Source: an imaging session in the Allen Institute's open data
# Inhibitory cells of mouse visual cortex keep signalling a motionless picture at the start of training

A picture that does not move might be expected to fade from the activity of visual cortex. Among the inhibitory neurons of this mouse it did not. Five seconds after a stationary grating appeared, these cells still identified it on nearly every trial. They distinguished gratings whose stripes ran in the same direction and differed, as far as the protocol tells us, only in where the black and white bars lay. One group of 24 cells stayed active for as long as one particular grating remained on the screen. When the gratings finally ended, a separate, more superficial set of cells nearly doubled its signal within seconds.

All of this rode on a large signal from the body. Running raised activity in nine of every ten cells, and a small movement before a lick recruited the population about as strongly as a new picture did.

## The circuit and the experiment

Inhibitory neurons in primary visual cortex (V1) fall into a few families, known from other work. Parvalbumin (PV) cells inhibit the cell bodies of excitatory neurons and follow their pooled activity quickly. Somatostatin (SST) cells inhibit dendrites and respond well to large, high-contrast patterns. VIP cells are active during arousal and mainly inhibit SST cells, which inhibit them in return. Layer 1, at the cortical surface, has its own inhibitory cells among the long-range feedback axons.

Here all the families carried the same calcium indicator, jGCaMP8s, so every family name attached to a recorded cell below is a guess. The recording covers 446 cell bodies in a column of V1 about 400 µm wide, in a four-month-old male. They lay in eight planes: one in layer 1 (36 µm deep, 39 cells), four upper planes (86–190 µm, 247 cells) and three deep planes (234–314 µm, 160 cells). "Deep" here means roughly lower layer 2/3. Activity is given as percent change from a cell's baseline fluorescence (ΔF/F).

This 15-minute session is the opening stage of a change-detection task (Groblewski et al., 2020). The head-fixed mouse was free to run and watched a stationary, full-screen grating. Every 6 to 12 seconds the grating switched between vertical and horizontal, 122 times in all. A drop of water followed each switch by 0.11 s, whatever the mouse did. There were four gratings, at 0°, 90°, 180° and 270°. Those 180° apart, called twins here, share an orientation and should be each other's negatives. About 20 s without a grating, presumably a blank screen, preceded and followed the series.

The mouse ran half the time, braked after switches, and drank. Its median delay to lick fell from 0.71 s over the first 20 switches to 0.43 s over the last 30. It may have been reacting to the water, so this does not show that it had learned the visual cue.

## A motionless grating leaves a lasting pattern

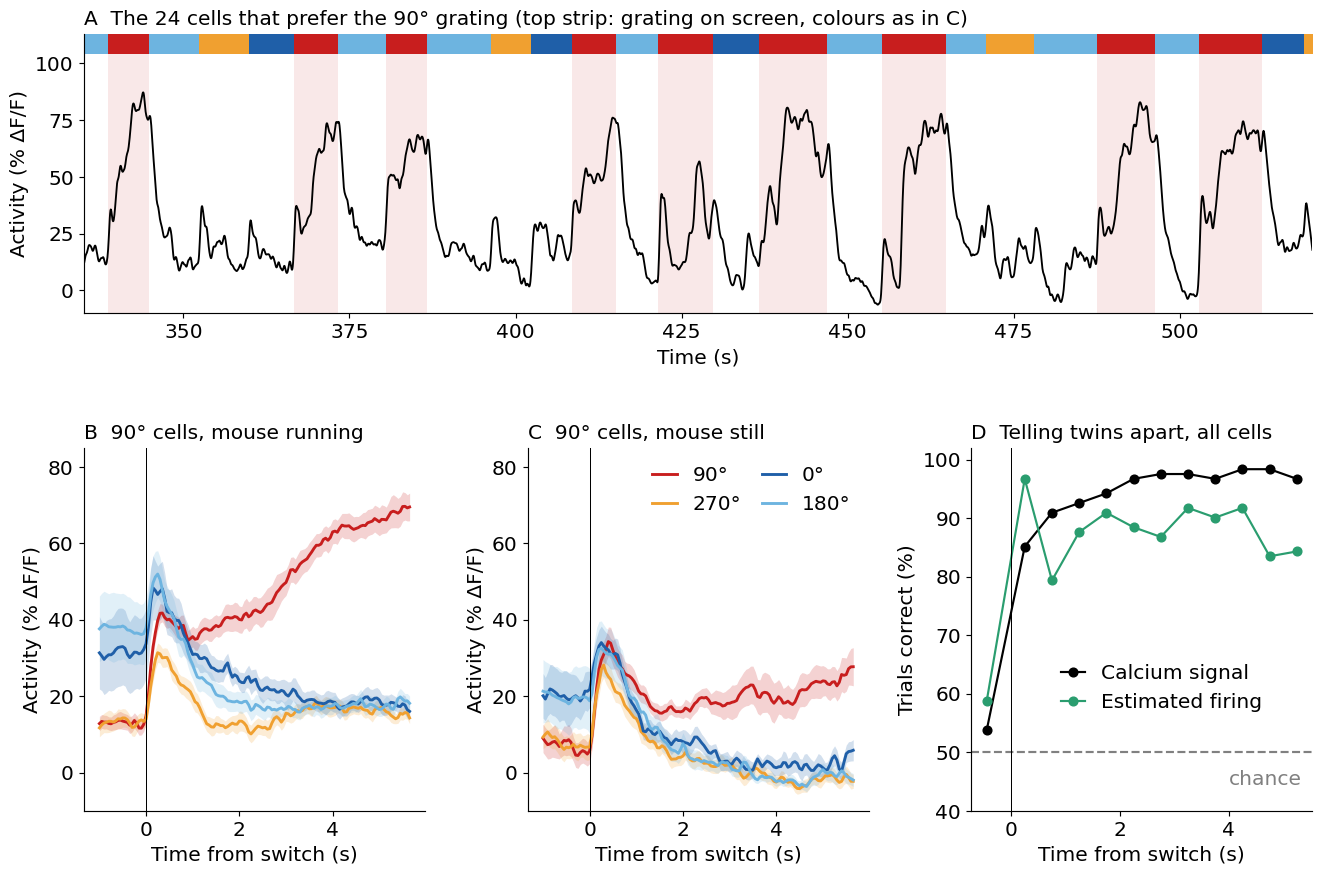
**1. Half the cells still report the grating seconds after it appeared.** Between 3.7 and 5.7 s after a switch, 236 of the 446 cells (53%) differed in activity among the four gratings, after allowing for running and slow drift. With the sequence of gratings shifted in time, the typical count was 7 and the highest 59. Selective cells made up 71% of the deep population and 43% of the rest. Yet mean activity across all cells differed by only 3–5 percentage points between gratings. The picture determined which inhibitory cells were active far more than how much inhibitory activity there was.

This late pattern identified the grating on 118 of 121 held-out trials, whereas running and licking identified it on 26%, which is chance. Twins were told apart on 96–98% of trials from two seconds onward (panel D). The calcium signal did worse in the first half second (85%), probably because it still carried the previous grating: estimated firing was most informative at onset (97%). Among the longest presentations, 23 of 25 were still identified at eight seconds. The pattern was not merely lingering calcium, because estimated firing in the late window also gave 93% correct among the four gratings.

Orientation had no special standing. It accounted for 31% of the variation among gratings, about the third expected for four unrelated pictures. Differences between twins accounted for the rest, and 171 cells distinguished at least one pair.

The likely source is excitatory input that is sensitive to where light and dark fall. A patch of V1 this small sees a limited part of the screen, so swapping the bars can transform its input. At least twice as many cells preferred 180° to 0° as the reverse. The other pair split evenly, with 66 cells for 90° and 59 for 270°. However, 90° led by about two to one on one side of the field and 270° on the other, perhaps following V1's map of visual space. Nearby cells were still only weakly alike, which suggests that each draws on its own mixture of inputs. Small eye movements may keep refreshing those inputs, but the eyes were not measured here.

**2. One grating holds a group of 24 cells at a high level.** These cells preferred the 90° grating to each of the other three. The corresponding groups for 180° and 0° had 12 and 2 members, and the 270° group had 16 to 35, depending on how running is allowed for. The 90° cells were scattered across the field, from 86 to 314 µm deep. They answered every kind of switch with a brief burst, but stayed high only under their own grating (panel A).

On running trials that were not used to pick the cells, their late activity was 68% under the 90° grating and 18% under its twin (panel B). In the still mouse the values were 22% and −2% (panel C). The curves for 0° and 180° start high because those gratings often followed 90°.

Their activity climbed during a presentation, from 41% at about 1.5 s to 70% after 5 s on running trials. Slow sensitization is known in V1, mainly in PV and VIP cells (Heintz et al., 2022), but much of this climb coincided with the mouse finishing its drink and running again. In the still mouse the climb was smaller and appeared on only 8 of 13 trials. The firm result is that the response persists, with late estimated firing at about half the rate of the opening burst.

Sustained firing to a large pattern, strengthened by running, fits what is known of SST cells (Dipoppa et al., 2018). Eight other cells did the reverse, sinking to 2% under the 90° grating from 17% under the others. The 90° cells might inhibit them, but once grating and behaviour were accounted for, the two groups barely fluctuated against each other (correlation −0.05). They may simply receive opposite visual input.

## Running, switching and drinking

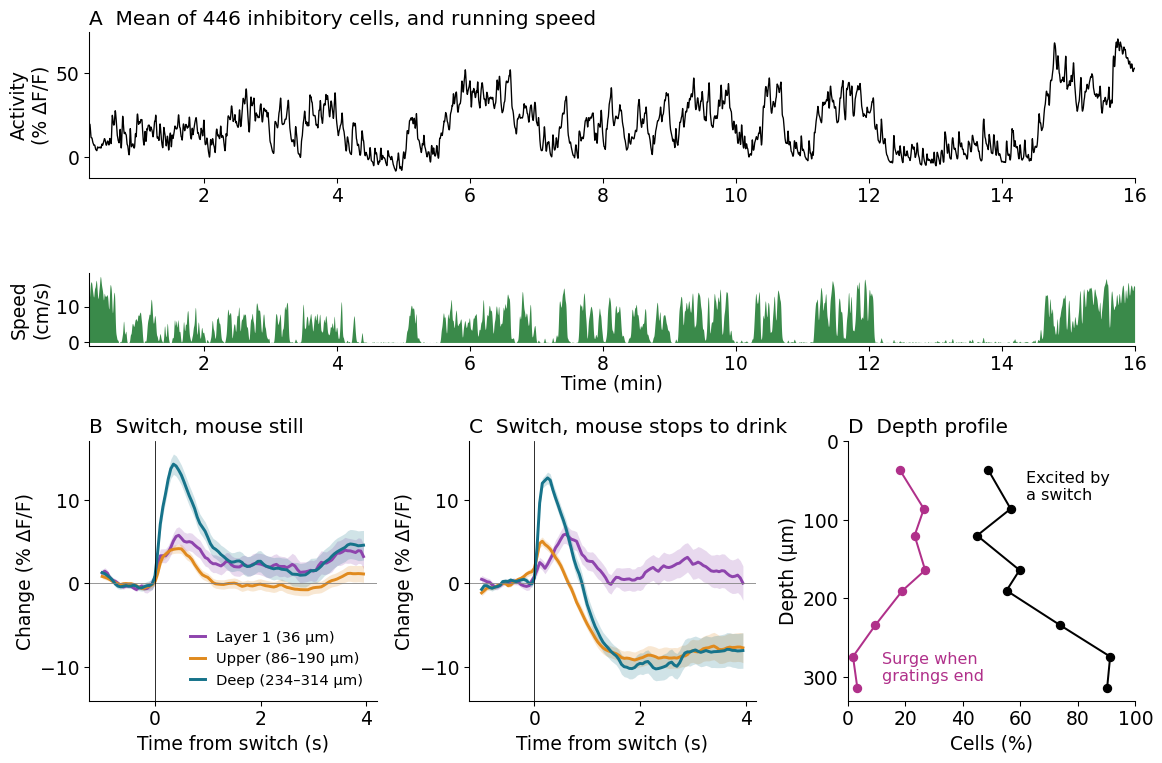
**3. Running lifts nearly every cell and doubles the lasting visual signal.** Activity rose with running in 395 cells (89%) and fell in five. The population averaged 29% during running and 4% at rest, and it followed speed with a correlation of 0.78 (panel A). In 96% of the excited cells the rise exceeded that of the surrounding tissue, so background glow does not explain it. A broad rise across inhibitory families during visual stimulation agrees with earlier work (Pakan et al., 2016). It probably reflects neuromodulators such as acetylcholine, together with stronger local excitation. Running cannot be separated here from the arousal that accompanies it.

Running also enlarged the differences between pictures. The burst just after a switch averaged 6.3% when the mouse had been running and 6.6% when it had been still, although braking could have hidden some gain. Within that burst, however, the difference between twins was about 1.5 times as large after running. The late difference between a selective cell's preferred grating and its twin was about 23 points during running and 11 at rest. A plausible reading is that running amplifies picture-specific input from the outset, more than the shared response to any change. The weaker pattern at rest was still enough to identify the grating on 96% of trials.

**4. The burst at a switch belongs mainly to the deep cells.** Switches excited 290 cells (65%) and suppressed six. Activity began to rise about 50 ms after the picture changed, before the water arrived and before the mouse braked, so the onset is visual. Among deep cells, 86% responded, and the mean rise in the first third of a second was 11%. In the upper planes and layer 1, about half responded and the mean rise was 3–4% (panels B and D). The surrounding inhibitory fibres carried a similar burst. Removing their signal completely lowered the responding fractions to 66% of deep cells and 30% of upper cells, which leaves the gradient intact.

The burst adapted little: in deep cells it was 15% over the first ten switches and 10–12% thereafter. PV cells, which become more common toward layer 4 and receive strong feedforward excitation, are likely carriers, though so broad a response probably includes other families.

**5. Layer 1 holds its average level when the mouse stops to drink.** On 46 trials the mouse slowed from about 10 to 2 cm/s after the switch. Two seconds later, upper and deep cells had both dropped by about 9 points, as their link to running predicts. Layer 1 had changed by +1 point (panel C), even though 64% of its cells otherwise rose with running. That flat average hides a split. Nine of the 39 layer 1 cells became more active during the pause, and about as many fell. Of the 407 cells below, only six rose and more than half fell.

For those seconds, the balance of inhibitory activity therefore shifts toward the layer where feedback reaches the tips of excitatory dendrites. One possible cause is release from inhibition: in auditory cortex, SST cells tightly control layer 1 cells (Abs et al., 2018). Another is an input related to reward. Layer 1 did fall during the four stops that had licking but no switch or water, which favours the second idea, although four is very few. Because every switch was rewarded, the effects of water and of a new picture cannot be separated.

## A burst without a new picture

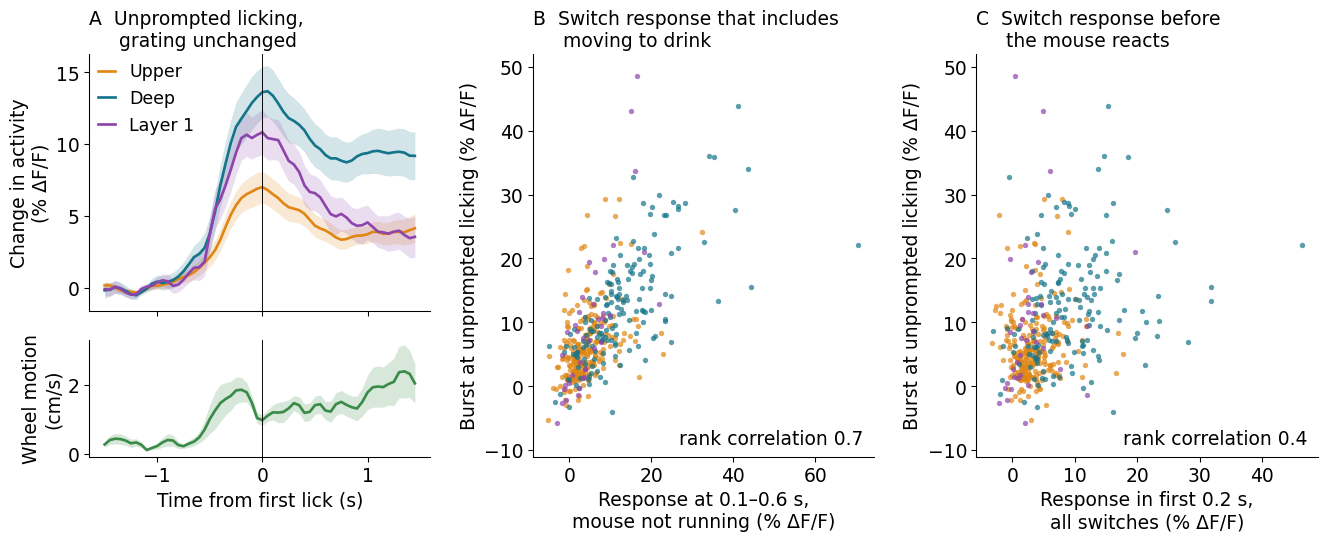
**6. Unprompted licking comes with a burst as large as that at a switch.** On 32 occasions the resting mouse began to lick at least three seconds after the last switch, with the grating unchanged and no new water. Inhibitory activity started rising about half a second before the first lick and peaked as the tongue reached the spout (panel A). The rise averaged 8.9%, compared with 7.4% after real switches in the still mouse. It involved 264 cells, and it was just as large when no running followed. Comparable moments without licking showed no rise. Unlike the switch burst, it was nearly as strong in layer 1 (10%) as in deep cells (12%).

Cells that responded strongly to switches also responded strongly here (rank correlation 0.68, panel B), but the mouse moves to drink after a switch too. For the first 0.2 s of the switch response, before the mouse reacts, the correlation was only 0.38 (panel C; 0.47 in the still mouse), close to that with running effects (0.36). Switches and movements thus recruit only partly the same cells. The burst also depended on the picture. The 90° cells rose by 27% when their grating was on the screen and by 9% under the others, which a mechanical shift of the brain would not readily produce.

The wheel twitched as the burst began, and larger twitches went with larger bursts (correlation 0.50). The event is therefore best read as part of a whole-body movement, and it is no evidence that V1 plans licks. My guess is that the mouse also moves its eyes, dragging the stripes across the retina and making its own visual transient. Rapid eye movements are known to bring both visual and non-visual input to V1 (Miura and Scanziani, 2022). A brief surge of arousal that amplifies the existing input would fit too.

## When the gratings end

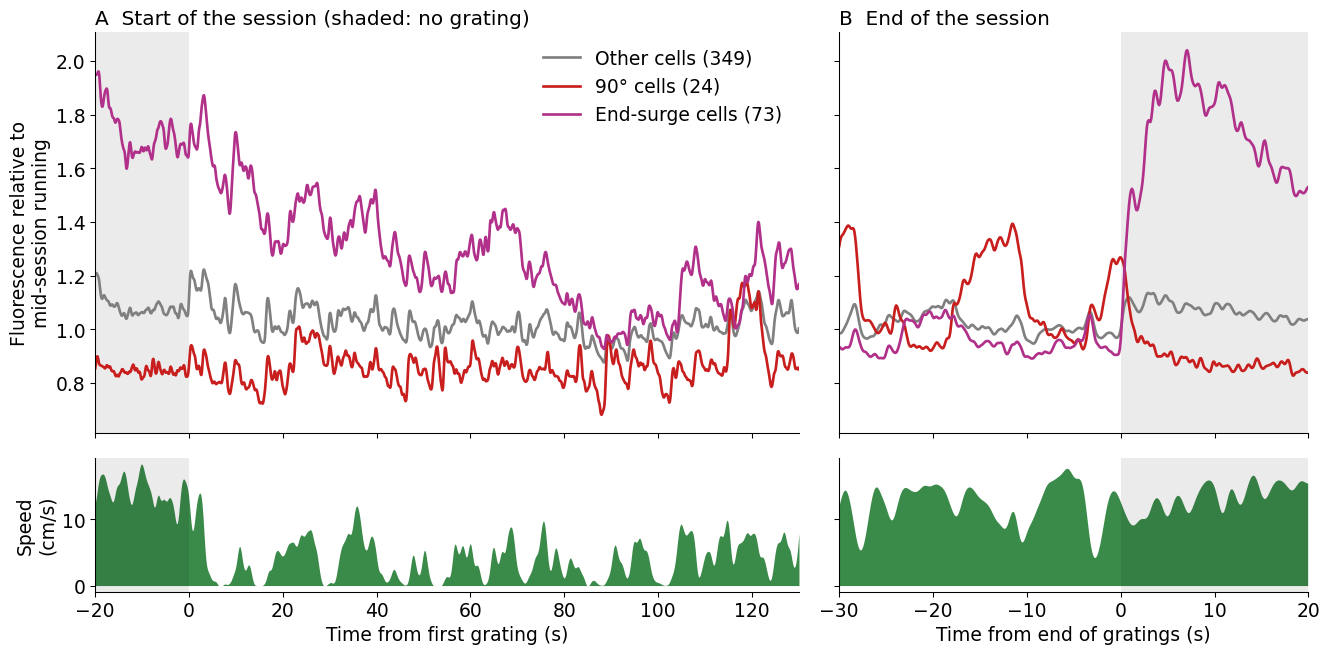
**7. A superficial population surges when the pattern disappears.** The gratings ended while the mouse ran steadily, at 12.6 cm/s before and 12.8 cm/s after. Over the following seconds, 73 cells (16%) increased their fluorescence by more than half, with a median rise of 89%. They began within a few tenths of a second, peaked at five to seven seconds, and were still elevated when the recording stopped (panel B). Meanwhile 21 of the 24 cells of the 90° group fell, as expected, since the last grating was theirs.

This happened only once, but it stood out. At other moments of steady running, typically five or fewer cells rose that much, although a run after a rest could recruit about as many as the ending did. Thirty-two cells more than doubled at the end, against at most 14 at other times. The surging cells made up 24% of the upper population and only 4% of the deep one, the reverse of the gradient for the switch burst.

The opening of the session gives an independent check. Before the first grating, these same cells stood at 1.67 times their mid-session running level, while other superficial cells stood at 1.10. Across all cells, the opening level predicted the final surge with a rank correlation of 0.69. Their high level at both ends of the session rules out simple bleaching or steady drift.

Their depth and behaviour suggest VIP cells, which are suppressed by high-contrast gratings that drive SST cells (Millman et al., 2020). On that account, removing the grating silences SST cells and releases VIP cells. But two observations do not fit such a simple seesaw. When the 90° cells fell at ordinary switches during running, the surging cells rose by only 3%. Nor did the first grating shut them off (panel A). They stood at 1.71 in its first seconds. During running they then declined to 1.46 over the first half minute, 1.28 over the next minute and 1.13 over the two minutes after that.

VIP cells are known to be driven by novel images and suppressed by ones seen for days (Garrett et al., 2020), so the slow decline may be the gratings becoming familiar. The 90° cells give a matching hint. They reached only 28% at the first showing of their grating, against 55–88% on all 17 later showings during running. Fading arousal is an equally live explanation. The mouse slowed after the opening seconds, and the surging cells rose again, to 1.24, when it resumed running after a long rest. They also sank from their final peak with no grating present.

## Two cells that go their own way

**8. Only two cells were reliably quieter during running.** Of the five that fell with running, three did so only after correction for the surrounding tissue. The remaining two both preferred the 270° grating.

One, at 120 µm, fell only slightly, from 43% to 38%. It was silent before the gratings, even though the mouse was running fast. Within a second of the first grating it gave its largest response of the session, 173%. It then held about 66% under its preferred grating and fell silent again when the gratings ended. The other, in layer 1, averaged 59% at rest and 36% during running, and reached 78% under the 270° grating against 24% under its twin. Some inhibitory subtypes are known to favour quiet states (Bugeon et al., 2022), and these may be examples. Their rarity here may reflect the constant strong stimulus, or a resting mouse that was still alert and licking.

## What this suggests about the circuit

In this one mouse, at the very start of training, inhibition in upper V1 worked on several time scales. Mostly deep cells marked each new picture for under a second, and the animal's own movements set off a burst that also engaged layer 1 strongly. Subsets of cells then signalled the picture for as long as it lasted, with a strength set by running. A superficial population was most active when the picture was absent and at the session's start, and quietened over minutes. If these calcium signals translate into transmitter release, excitatory neurons viewing an unchanging scene receive continuing inhibition from a set of cells specific to that scene. Whether the three roles belong to PV, SST and VIP cells is a prediction that molecular identification of these neurons could test.

